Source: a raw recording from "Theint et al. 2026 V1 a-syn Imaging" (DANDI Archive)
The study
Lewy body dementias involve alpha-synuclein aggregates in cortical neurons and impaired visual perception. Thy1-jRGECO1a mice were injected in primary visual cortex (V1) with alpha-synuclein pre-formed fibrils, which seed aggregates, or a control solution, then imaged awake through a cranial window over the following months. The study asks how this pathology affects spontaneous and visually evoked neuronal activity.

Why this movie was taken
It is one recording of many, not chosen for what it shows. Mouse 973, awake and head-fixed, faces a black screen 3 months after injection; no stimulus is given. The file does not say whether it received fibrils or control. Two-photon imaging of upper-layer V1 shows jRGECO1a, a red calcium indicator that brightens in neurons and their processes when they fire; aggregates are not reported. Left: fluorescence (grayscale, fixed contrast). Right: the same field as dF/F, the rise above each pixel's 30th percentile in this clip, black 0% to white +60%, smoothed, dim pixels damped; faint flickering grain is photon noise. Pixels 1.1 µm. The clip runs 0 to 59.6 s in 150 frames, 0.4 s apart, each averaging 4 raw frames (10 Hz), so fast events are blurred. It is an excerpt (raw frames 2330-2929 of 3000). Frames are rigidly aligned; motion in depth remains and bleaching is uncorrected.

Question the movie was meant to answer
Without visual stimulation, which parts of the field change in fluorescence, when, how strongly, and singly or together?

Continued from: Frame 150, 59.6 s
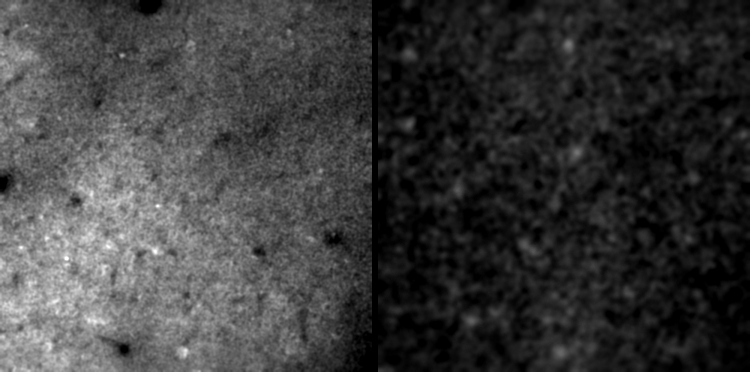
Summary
In awake V1, excitatory neurons receive recurrent, thalamic and arousal-related input. Spikes admit calcium, which brightens jRGECO1a until the calcium is cleared. In other work on these transgenic lines the V1 signal halves in 110 to 180 ms (PMC6181368), so a single burst fits within one 0.4 s step. Without a stimulus, this network fires sparsely: a few scattered cells flare at a time, mostly for a single step, and the active set keeps changing. Some cells recur, such as the upper member of a pair left of centre (8.4, 14.0, 21.6, 24.0-24.4, 29.6-30.0 s), a soma below centre (10.8, 44.8-45.6, 48.0, 49.6-50.4 s) and an upper-left cell (20.4-21.6, 35.6, 38.0-38.4 s).

Wider episodes, in which the neuropil rises and several cells join, occur at 8.0-8.4, 10.8, 20.4-21.6, 28.4-30.4 (the strongest), 34.8-35.2, 42.4-42.8, 44.8-45.2 and 54.0-54.4 s. Field-wide lows appear at 3.6-4.4, 9.6-10.0, 26.0-26.4, 43.6-44.4, 46.0, 47.2, 50.8 and 58.4-59.2 s, with a shallower one at 34.4 s. In the deepest lows the neuropil is about 16% dimmer than in the wider episodes, yet tiny bright points that never flash keep their brightness to within a few percent. The lows are therefore probably real falls in calcium from lapses of shared input, not depth movement. Small depth shifts remain likely at 40.4-42.4 s and possible near 14, 24-26 and 28.8-31 s. The clip ends with a diffuse rise at 59.6 s.

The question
Largely answered. Two components change. Scattered somata and probable dendrites rise strongly, often by tens of percent and repeatedly to the +60% limit or beyond (for example 9.2, 21.6, 25.2, 29.6, 45.6 and 54.0 s), usually singly or in small groups. The neuropil changes by only several to about 15 percent, together across most of the field, and sometimes unevenly (12.8, 49.6 s). More cells are active when the neuropil is high (10.8, 29.6, 42.4 s) and fewest in its lows, but cells also signal over a low background (24.4, 32.0, 46.4, 56.4-57.2 s), and most pairs of cells are nearly uncorrelated. Spike-level synchrony cannot be judged at 0.4 s, and a dark frame does not prove that every neuron is silent. With treatment unknown and one clip, no effect of alpha-synuclein can be inferred.

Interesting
1. Two adjacent lower-left cells sometimes signal in overlapping turns (49.6-50.4 s, perhaps 51.2 and 54.0 s), but over the whole clip they are active together more than chance predicts. Shared input with different thresholds or burst lengths may explain this better than mutual suppression through inhibition. Confidence is low, since light from one cell can spill into the other. Test with faster volumetric imaging and correlations against distance-matched shuffles.

2. Lows begin and end within one to a few steps across the whole field, and the number of active cells follows the neuropil with no clear lead by either, at this sampling. The network may switch between states of shared drive, perhaps with arousal. Confidence is moderate that the lows are neural and low on their cause. Test by aligning many lows with pupil and locomotion records, using a calcium-independent reference label to measure depth.

3. Tiny bright points in raw fluorescence keep their place from 0.0 to 59.6 s without matching dF/F flashes, even as somata fade. In other work jRGECO1a accumulates in lysosomes (PMC4846379), including in these Thy1 lines (PMC6181368), so these may be such deposits, or autofluorescent lipofuscin. Their persistence is fairly certain, their identity is not. Test with LAMP1 staining, spectral imaging and phospho-synuclein labelling, comparing both treatments.

